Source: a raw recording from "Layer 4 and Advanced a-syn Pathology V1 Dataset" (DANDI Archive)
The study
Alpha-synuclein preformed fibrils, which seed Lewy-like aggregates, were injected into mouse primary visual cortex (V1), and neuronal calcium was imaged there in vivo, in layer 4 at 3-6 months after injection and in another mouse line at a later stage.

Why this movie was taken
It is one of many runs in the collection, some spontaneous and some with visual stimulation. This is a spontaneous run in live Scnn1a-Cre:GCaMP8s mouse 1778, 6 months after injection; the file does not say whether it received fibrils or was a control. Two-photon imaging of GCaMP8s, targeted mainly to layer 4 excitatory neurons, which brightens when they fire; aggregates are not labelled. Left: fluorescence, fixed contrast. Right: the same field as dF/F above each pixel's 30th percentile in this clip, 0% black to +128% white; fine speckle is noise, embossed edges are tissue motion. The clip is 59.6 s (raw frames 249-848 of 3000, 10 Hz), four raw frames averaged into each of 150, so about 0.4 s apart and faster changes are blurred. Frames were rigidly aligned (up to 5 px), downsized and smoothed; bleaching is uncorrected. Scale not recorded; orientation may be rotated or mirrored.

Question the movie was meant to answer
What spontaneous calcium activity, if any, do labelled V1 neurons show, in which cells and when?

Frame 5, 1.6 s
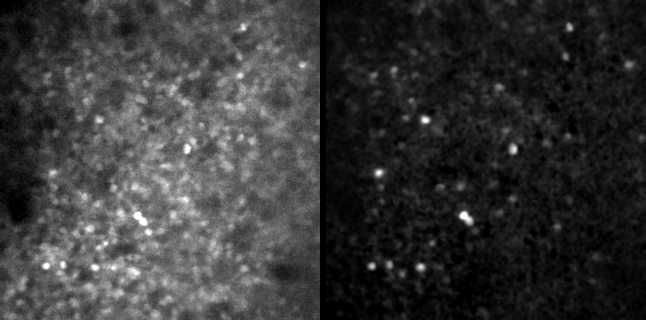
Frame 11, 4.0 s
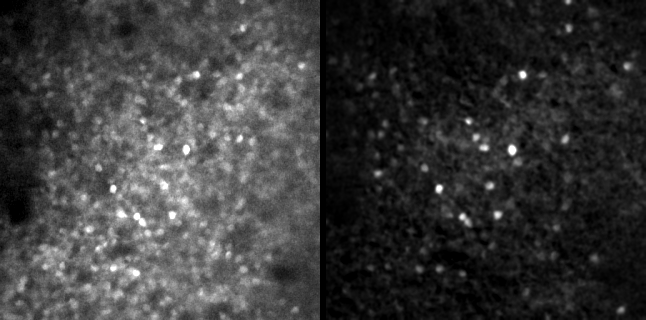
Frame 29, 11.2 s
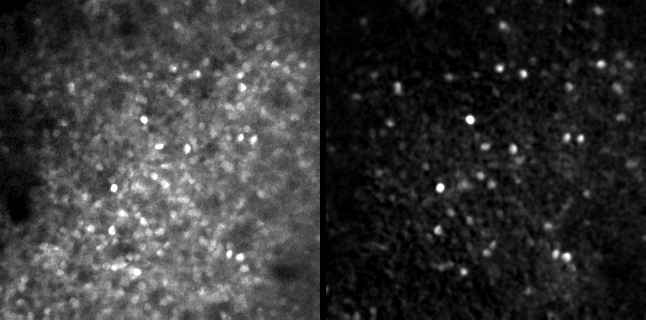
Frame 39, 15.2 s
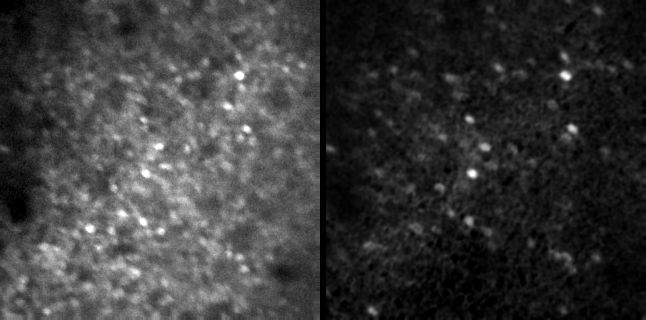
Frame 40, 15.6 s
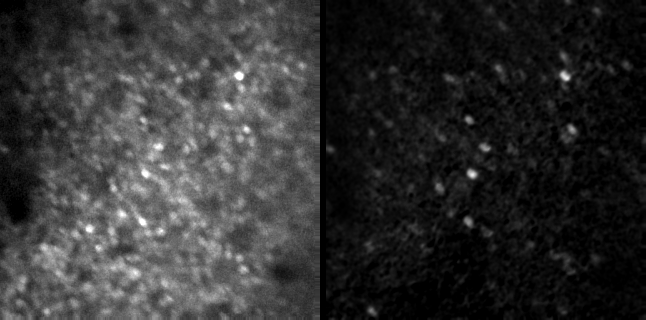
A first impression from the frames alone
Cells that fired one after another over about 14 s are later gathered within a few seconds, in a different order. Seen: the mid-field somata active at 33.6-34.8 s sit where cells came on in a staggered way between 1.6 and 15.2 s, including the central soma that was strong only around 15.2-15.6 s. In the second episode the upper-central soma comes on at 27.6 s, before several cells that had preceded its strong firing the first time. Membership therefore looks conserved while order does not. Inference: this fits shared excitability or recurrent links better than replay of a fixed sequence.

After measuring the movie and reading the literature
Cell group reactivates; claimed spread-then-gathered contrast is wrong
In a one-minute recording of mouse visual cortex, 12 of 18 nerve cells active in a late moment had also been active in an earlier episode, but that earlier episode was just as bunched in time, and two episodes are too few to show that the firing order changes.

Tests this finding needs but cannot get here: order in the unaveraged full run, more than two episodes, and any record of gaze or running. One test that could be run came out against: the resemblance between episodes 1 and 2 (r=0.32) disappears after regressing out trend, brightness, sharpness and motion (-0.02). That regression can also remove real activity, but shared drive is therefore inferred, not shown.

What is seen: 12 of 18 mid-field somata active at 33.6-34.8 s had been active at 1.6-15.2 s, against 6.2 expected; field-wide 24 of 38, and 22 of 35 with neighbouring positions thinned. Against a circular-shift null the field-wide fraction holds (p=0.001) but the mid-field fraction does not (p=0.066). The windows were chosen because they looked striking, and similar ratios occur in arbitrary windows of other movies.

The reader's timing contrast is wrong. For 17 shared cells, half-rise times spanned 6.7 s in the first episode and 6.3 s in the second; 15 of 17 were co-active at 8.0 s, against at most 13 of 17 in the supposed gathering. Stills caught the crest of a build-up that began near 25.5 s. The central soma also fired at 6.8-8.8 s.

Order is undecided. Six of 16 other cells preceded the upper-central soma first and followed it later, but seven still preceded it. Rank correlation is +0.30, -0.26 or -0.01 depending on threshold. A tight planted order was detectable; loose ones were not tried.

In the same mouse's other clip (174 shared positions), pair correlations are conserved (rho=0.20). The set's excess co-activity is 0.068 (144 of 230 pairs, 18 of 22 cells, p=0.009), 0.024 after full regression (p=0.02), and not significant without the first 12 s (p=0.074). A different group does as well, so nothing marks this set as special.

Could processing have produced it? Four-frame averaging and smoothing blur onsets by about 0.4 s, too little to create 6 s spans. The 30th-percentile display in a 60 s excerpt favours cells active under most of the time, and a 600 of 3,000 frame excerpt leaves only two episodes. Slow focus or brightness drift could inflate population similarity; it is unlikely to brighten single somata up to about 100% over their surround.

Nearest known work is PMC8376248: recurring layer 2/3 V1 ensembles with turnover. What remains here is one layer 4-targeted example of that. Fibril effects are untestable. Low score.

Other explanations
1) Shared input: gaze on a static scene, running or arousal. For: joint ten-second plateaus; other groups switch near 27, 38 and 49 s. No behaviour recorded. About 0.35.
2) Local recurrent links. Nothing here separates this from 1. About 0.2.
3) Individual excitability without coupling. For: modest overlap, mid-field fraction p=0.066. Against: excess co-activity in the second clip, itself fragile. About 0.3.
4) Slow focus drift or brightness changes. For: a check regression and a check background correlation. Against: background texture did not return in episode 2 (r=-0.014), individual somata rise up to about 100% over surround, anatomy looks stable. About 0.1 as the main cause.
5) Fixed sequence. For: rho +0.30 at 25%, 9 concordant vs 3 discordant pairs. Against: 15 vs 34 and 24 vs 46 at 50 and 75%; field-wide rho 0.05. About 0.05.
6) Fibril pathology: untestable, injection status unknown.

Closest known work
PMC8376248 (opened), the nearest: spontaneous ensembles in awake mouse V1 with partial turnover (42% of active neurons common to sessions 5 min apart). Differs: layer 2/3; it reports persistence of sequences in ~1 s windows. Left as new here: only a layer 4-targeted example over ten-second episodes, with order unresolved.
PMC8643497 (opened): fibril-seeded mice, layer 2/3 somatosensory cortex; raised spontaneous activity and whisking-associated correlation. Different area and layer; no recruitment order in the passages read.
PMC2580731 (opened): recruitment order preserved under time warping in cultured networks; evoked, fast, in vitro.
PMC4338011 (opened): spontaneous layer 2/3 V1 correlations, awake vs anaesthetised; no order analysis in the passages read.
PMC9197391 (abstract only): excitability in ensemble formation, slices.

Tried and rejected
Needed but impossible here: onset order in unaveraged 10 Hz data over the full 3,000-frame run; gaze, pupil or running; more episodes.
Run, went against the reading: nuisance regression of episode similarity (0.32 to -0.02 or -0.10); second clip without first 12 s (p=0.074); E3 set conserved about as well.
Run, no support: best whole-field match at >=16 s lag did not exceed its circular-shift null in any movie (main 0.43 vs null mean 0.49, p=0.83). The null lay above the data in all six, so it may be uninformative; an earlier version used too short a lag. Sliding-window overlap ratio: main movie not unusual.
Positive control: a planted fixed order (17 cells, 6.4 s span, 1 s jitter) was detected in 100% of runs; looser orders were not simulated.
Other: E1-only cells also show slight excess in the second clip (0.026, p=0.04). The shared set is spatially clustered (median distance 119 vs 146 px, p=0.001). In the second clip its mean trace is highest in the opening frames (0.16), with a small rise near 17-18 s (0.11 vs 0.03).

